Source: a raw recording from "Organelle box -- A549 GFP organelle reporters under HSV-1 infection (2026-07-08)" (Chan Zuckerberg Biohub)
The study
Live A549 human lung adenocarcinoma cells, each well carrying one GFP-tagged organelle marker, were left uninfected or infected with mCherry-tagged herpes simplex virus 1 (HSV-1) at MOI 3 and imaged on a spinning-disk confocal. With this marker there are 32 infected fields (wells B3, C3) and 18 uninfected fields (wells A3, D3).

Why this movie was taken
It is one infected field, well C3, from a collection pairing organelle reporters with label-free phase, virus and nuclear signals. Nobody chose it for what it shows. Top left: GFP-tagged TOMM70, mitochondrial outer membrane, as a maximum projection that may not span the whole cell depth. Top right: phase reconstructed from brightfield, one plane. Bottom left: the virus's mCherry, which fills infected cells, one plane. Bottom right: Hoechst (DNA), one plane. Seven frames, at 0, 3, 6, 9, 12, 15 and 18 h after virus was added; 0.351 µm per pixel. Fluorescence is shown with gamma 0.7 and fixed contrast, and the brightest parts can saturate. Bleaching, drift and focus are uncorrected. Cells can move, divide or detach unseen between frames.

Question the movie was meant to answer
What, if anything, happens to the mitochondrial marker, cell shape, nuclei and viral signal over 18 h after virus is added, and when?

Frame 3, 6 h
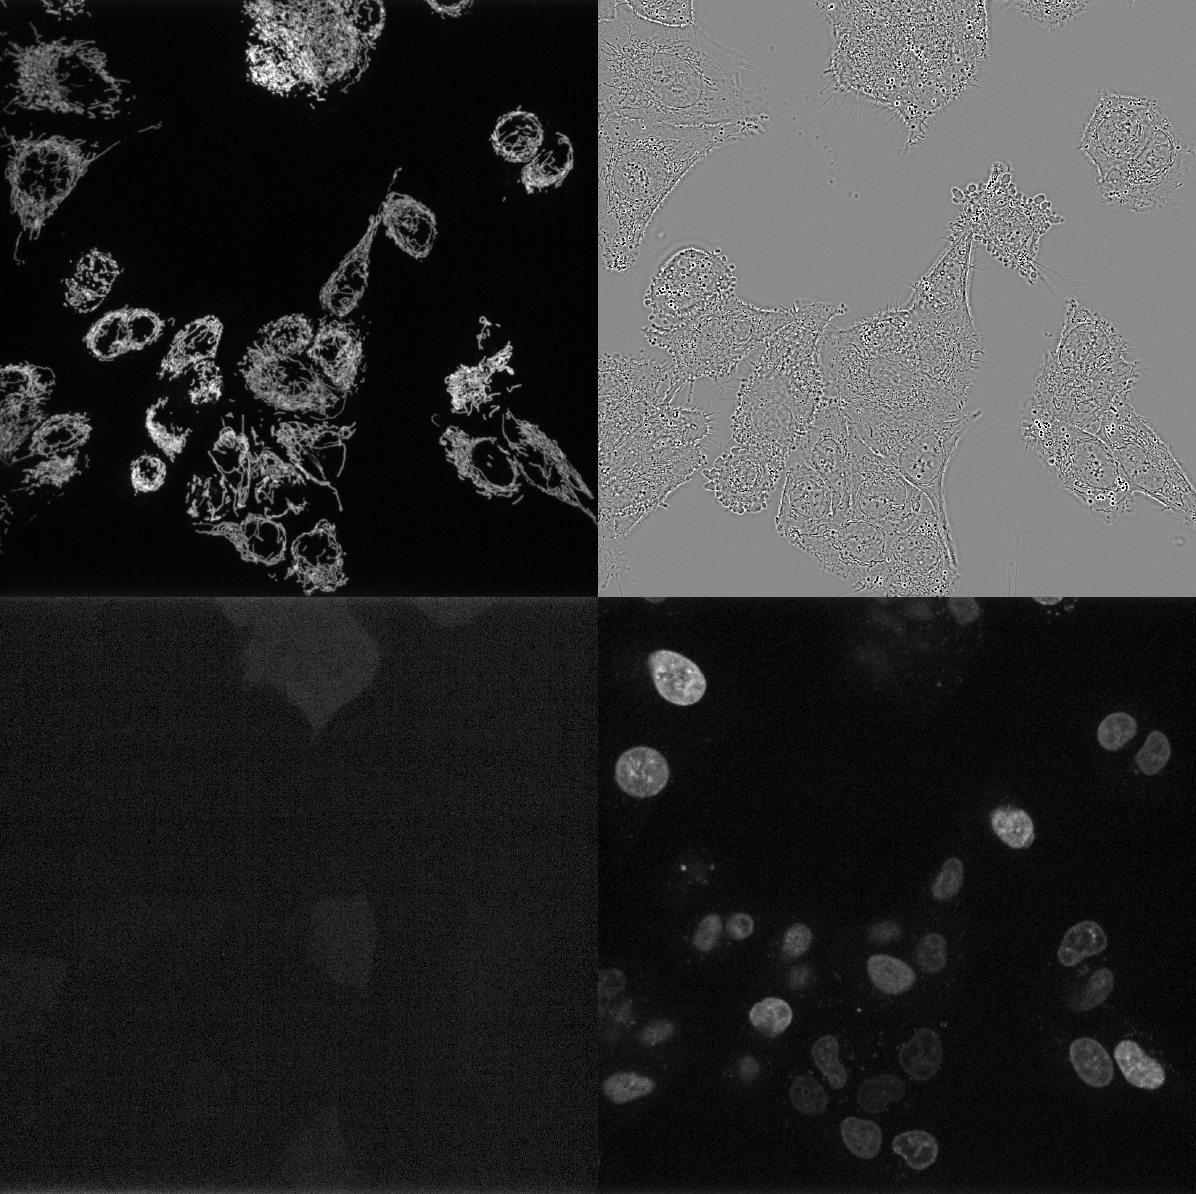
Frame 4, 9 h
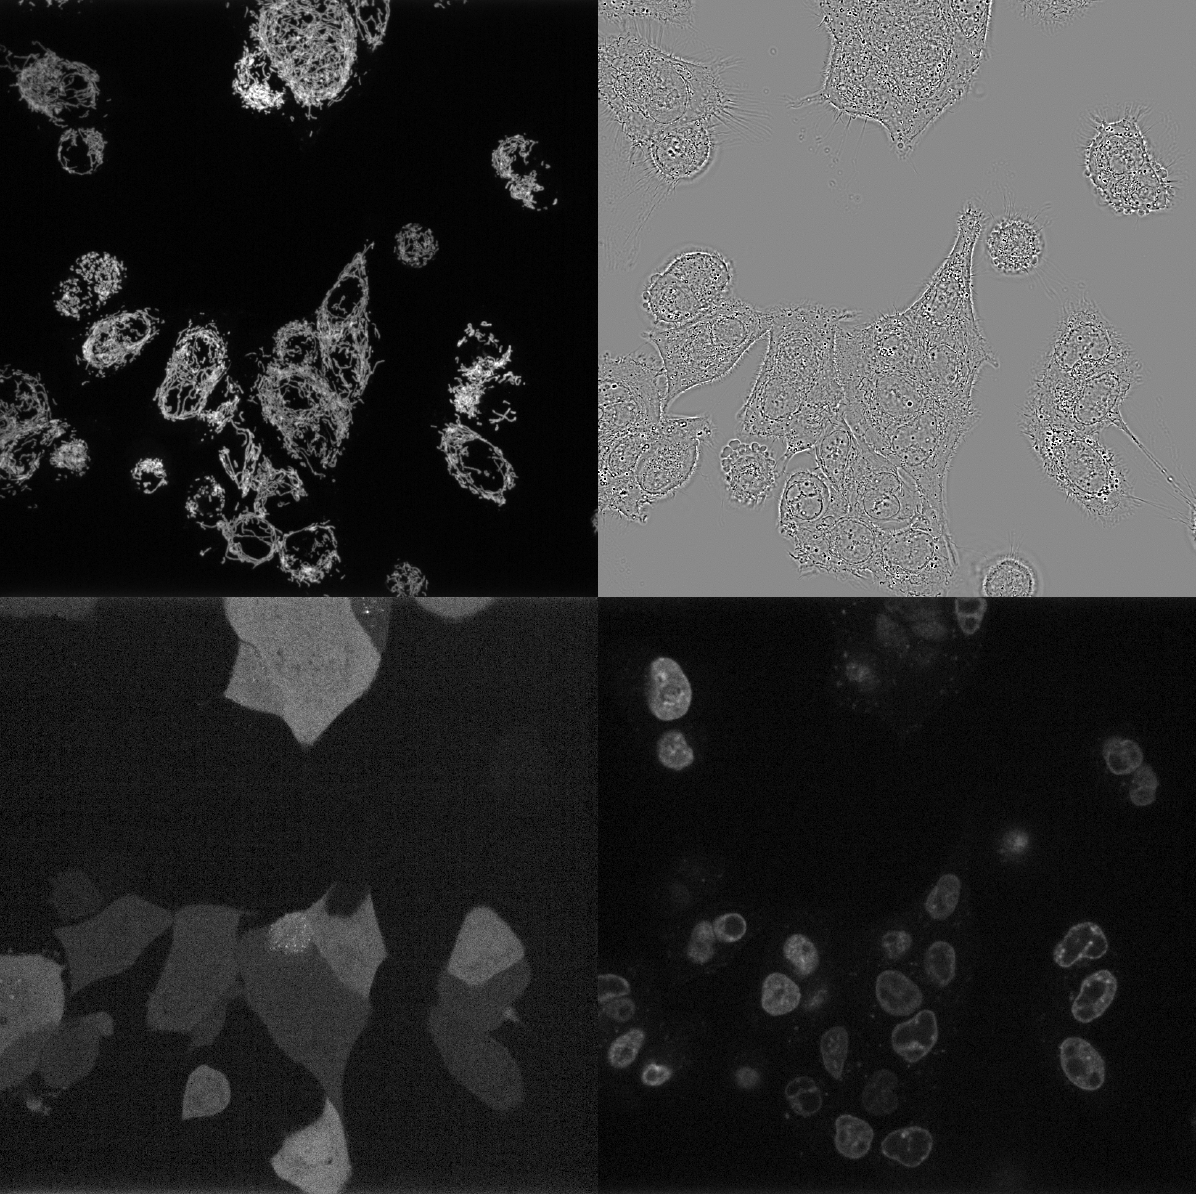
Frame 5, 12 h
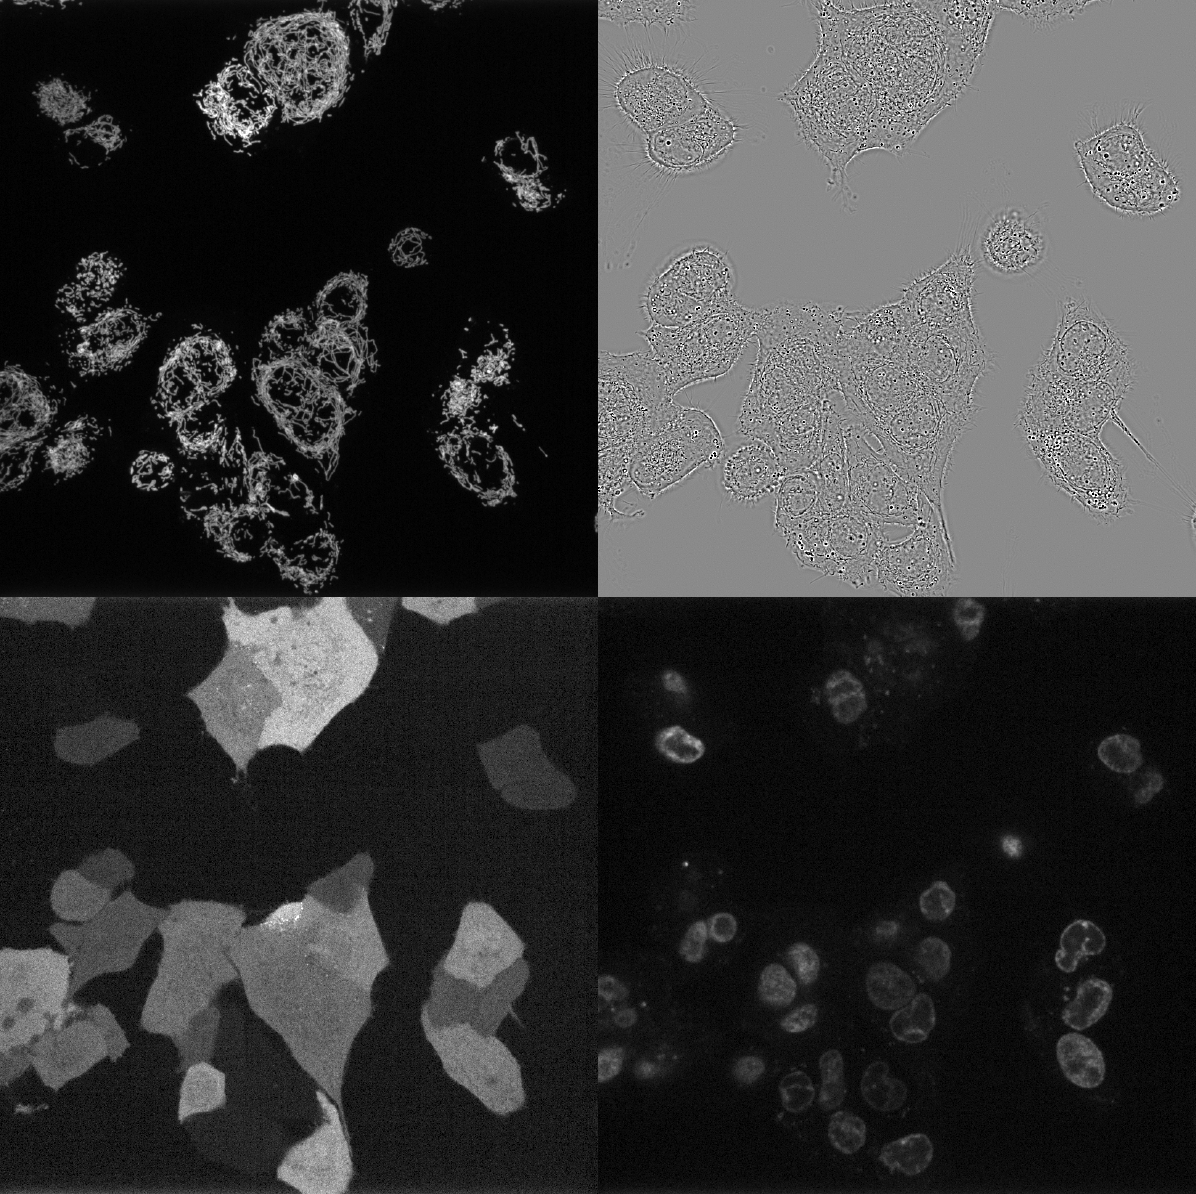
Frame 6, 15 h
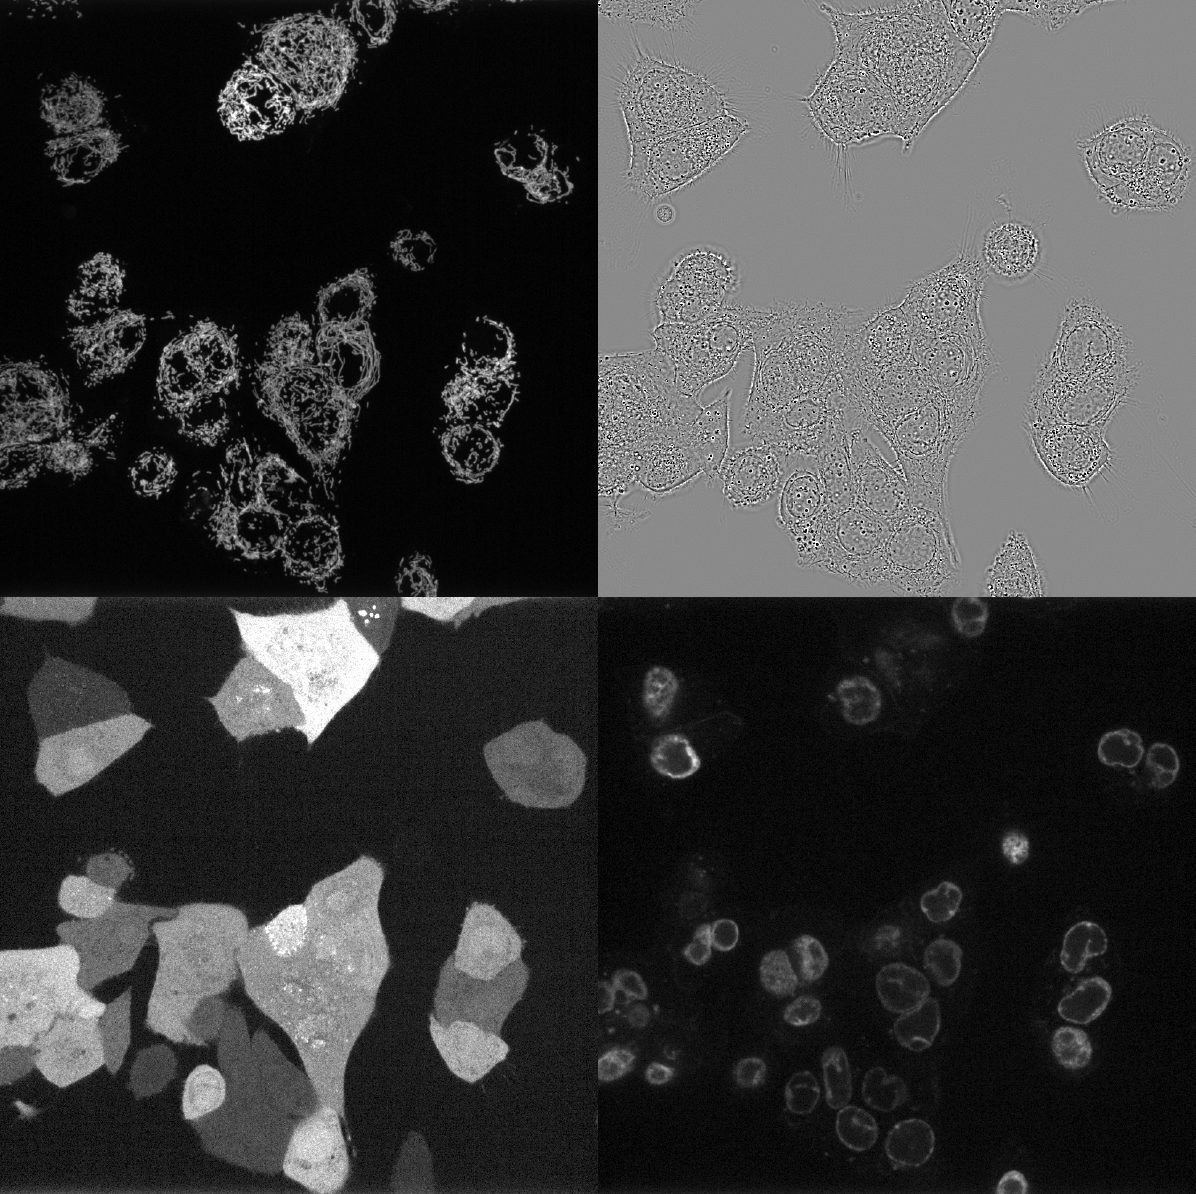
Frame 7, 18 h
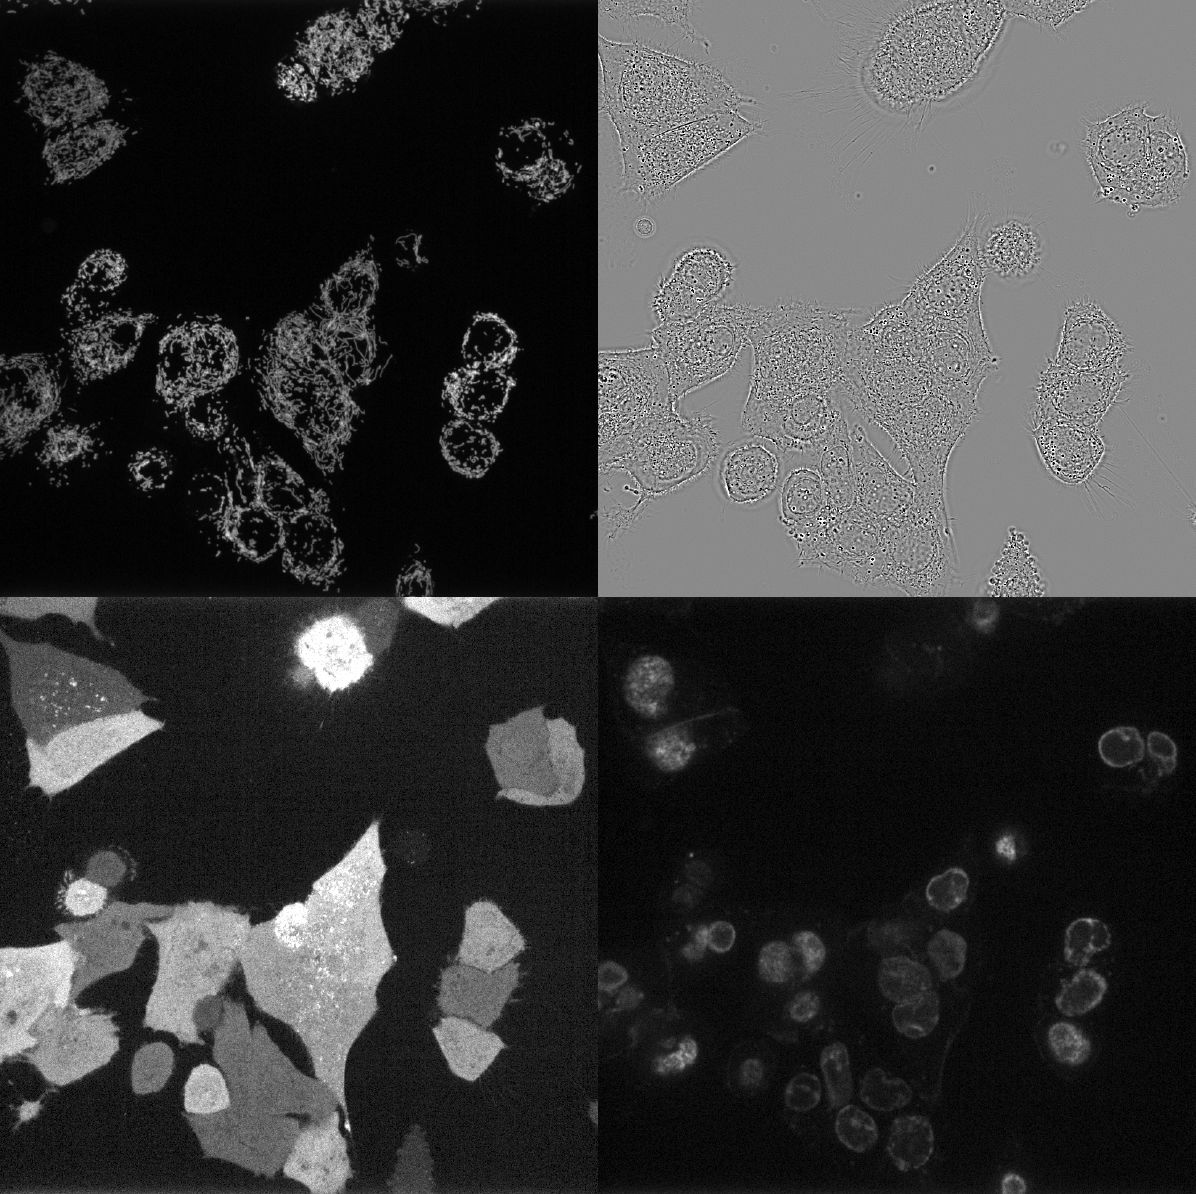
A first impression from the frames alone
MCherry evens out border by border across the central island, as if cells fused one after another while one neighbour was left out. Seen: at 9 h the island has a brighter right-hand cell, a dimmer lower cell and a nearly dark upper cell with clear steps between them. By 12 h the right/lower step is faint while the upper cell is still clearly dimmer. By 15 h the upper step is also gone, and nearly even signal spans several nuclei. The speckled neighbour keeps a sharp outline, so the convergence is selective. Knowledge: HSV-1 glycoproteins on infected-cell surfaces can fuse neighbours, although many strains do so little. Inference: sequential fusion would explain two borders vanishing in turn. Independent convergence is a real alternative: the upper-right pair was nearly even at 15 h and then regained a border, and the island's upper end is brighter again at 18 h. Thickness changes in a single plane could cause that last difference.

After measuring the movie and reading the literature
Infected neighbours brighten alike; fusion remains unproven
Three neighbouring herpes-infected cells that first glow at very different levels come to look similar over nine hours, but other touching cells that start far apart converge too (5 of 5 pairs), so separate build-up of the viral marker can explain most of it and cell fusion is neither shown nor excluded.

The tests that would decide fusion (bleaching, a membrane marker, minute-scale sampling, two-colour mixing) cannot be run on this movie. What follows is what intensity alone can say about one island in one field.

Seen: after linearising the display, both island borders converge in ratio. Right, lower and upper cells read 167, 60 and 10 at 9 h; 341, 222 and 127 at 12 h; 498, 400 and 447 at 15 h; 617, 438 and 734 at 18 h.

The right/lower border has not gone at 12 h: a step of +0.33 to +0.38 exceeds the interior null of 0.16, and the absolute difference does not decay (113, 131, 100, 199). The gamma display makes it look faint. At 15 and 18 h the evidence is split. A step at the same lateral place exceeds a fixed-position null (0.18, 0.22 against 0.16, 0.15) but not a stricter search null (0.18, 0.23 against 0.32, 0.24), and the middle of the border shows none at 18 h. The upper/right border is clear at 12 h and not detectable from 15 h, as the reader said. At 18 h the upper cell is about 20% brighter, which mixing alone would not produce, though thickness or saturated puncta (8%) could.

Controls: of 12 other hand-picked pairs in four infected movies, 7 converged and 5 diverged. Of pairs first seen at a ratio of 2 or more, 5 of 5 converged, and 4 of 5 still had a border at 18 h. Convergence therefore does not need fusion. Against this, those 4 stopped at 1.69-2.38, while upper/right reached 1.17, and the best-matched control, at the left edge, loses its significant step too. The left neighbour, behind a dark gap, still matches the lower cell within 10% from 12 h, so chance equality happens. GFP gives no gap between upper and right cells, so mitochondria do not settle it.

Untested: cause. I judge separate accumulation most likely (about 60%), upper/right fusion about 30%, the full sequence about 12%. Two candidate earlier syncytia (the two-nucleus lower area; a six-nucleus region in C_3_9) are inferred only.

Could the data handling produce it? Gamma, single-plane mCherry, reduced size, saturation and 3 h gaps can hide steps and explain part of the faint border and late gradient; they do not create the measured convergence. The mCherry panel is one plane, so maximum projection affects only GFP.

The record is silent on this. The nearest opened paper, PMC5671993, reports mCherry onset differing by more than 3 h between HSV-1-infected cells; PMC5962101 and PMC10675736 report rare, strain-dependent fusion. Little is left as new.

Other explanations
1) Upper and right fuse between 12 and 15 h: about 30%. For: step lost, ratio 2.7 to 1.17, no GFP gap. Against: order reverses at 18 h; rises of 300 or more in 3 h also occur in other ROIs (+317, +358, +498).
2) Sequential fusion of all three (first reader): about 12%. Needs right/lower to have opened by 12 h, when a step of +0.33 to +0.38 is still above null, so the stated order is disfavoured.
3) Narrow pore or slow leak between right and lower: about 8%; untested. Percentages for 1-3 overlap.
4) Thickness, tilt or overlap in the single mCherry plane: likely contributor to the 18 h upper gradient and blurred mid-border; cannot create the 9-15 h rise of the upper cell.
5) Gamma and saturation: explain why the 12 h right/lower step looks faint; convergence survives linearisation.
6) Earlier fusion, before mCherry is bright: the lower area holds two nuclei, apart at 6 h and in one even mCherry area at 9 h; C_3_9 has one region with about six nuclei, even within about 15% across its neck at 9-18 h. These are 2 candidates, neither proved; chance matching and cell sliding remain.

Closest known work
Nearest: PMC5671993 (opened at keyword passages): mCherry HSV-1, Vero cells, MOI 5, onset differs by more than 3 h between cells. Same: staggered single-cell mCherry rise. Differs: nuclear mCherry, no neighbour borders. What is left: only that touching A549 cells then become alike, a small corollary.
PMC5962101 (opened at keyword passages): fusion rarely occurs in HSV-1 infection; syncytial mutants or salubrinal cause it. Same: the rival mechanism. Differs: fixed cells, ZO-1 outlines.
PMC10675736 (opened at keyword passages): HB94 fuses strongly with gathered nuclei, HN19 little. Same: strain-dependent syncytia. Differs: fixed staining.
PMC10901367, PMC5676043, PMC12153267 (abstracts only): single-cell variability.

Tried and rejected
Counting touching nuclei: infected fields already 0.48-0.68 at 0 h, 0.48-0.55 at 18 h; one control 0.47->0.24; segmentation noise, no conclusion. Sigmoid fits at upper/right depend on placement. Fixed-position null: some boxes ran over cell edges, so only the lower-cell null was used. Search null: stricter, and it withdrew my earlier claim that the right/lower step and the left-edge control border are established at 15-18 h. GFP gap test for upper/right: no gap, so the earlier argument from mitochondrial rings is withdrawn. Pairs and ROIs were placed by hand, not blinded; some ROI ratios change with placement (left-edge 15 h 1.35 or 1.18; arc/upper).

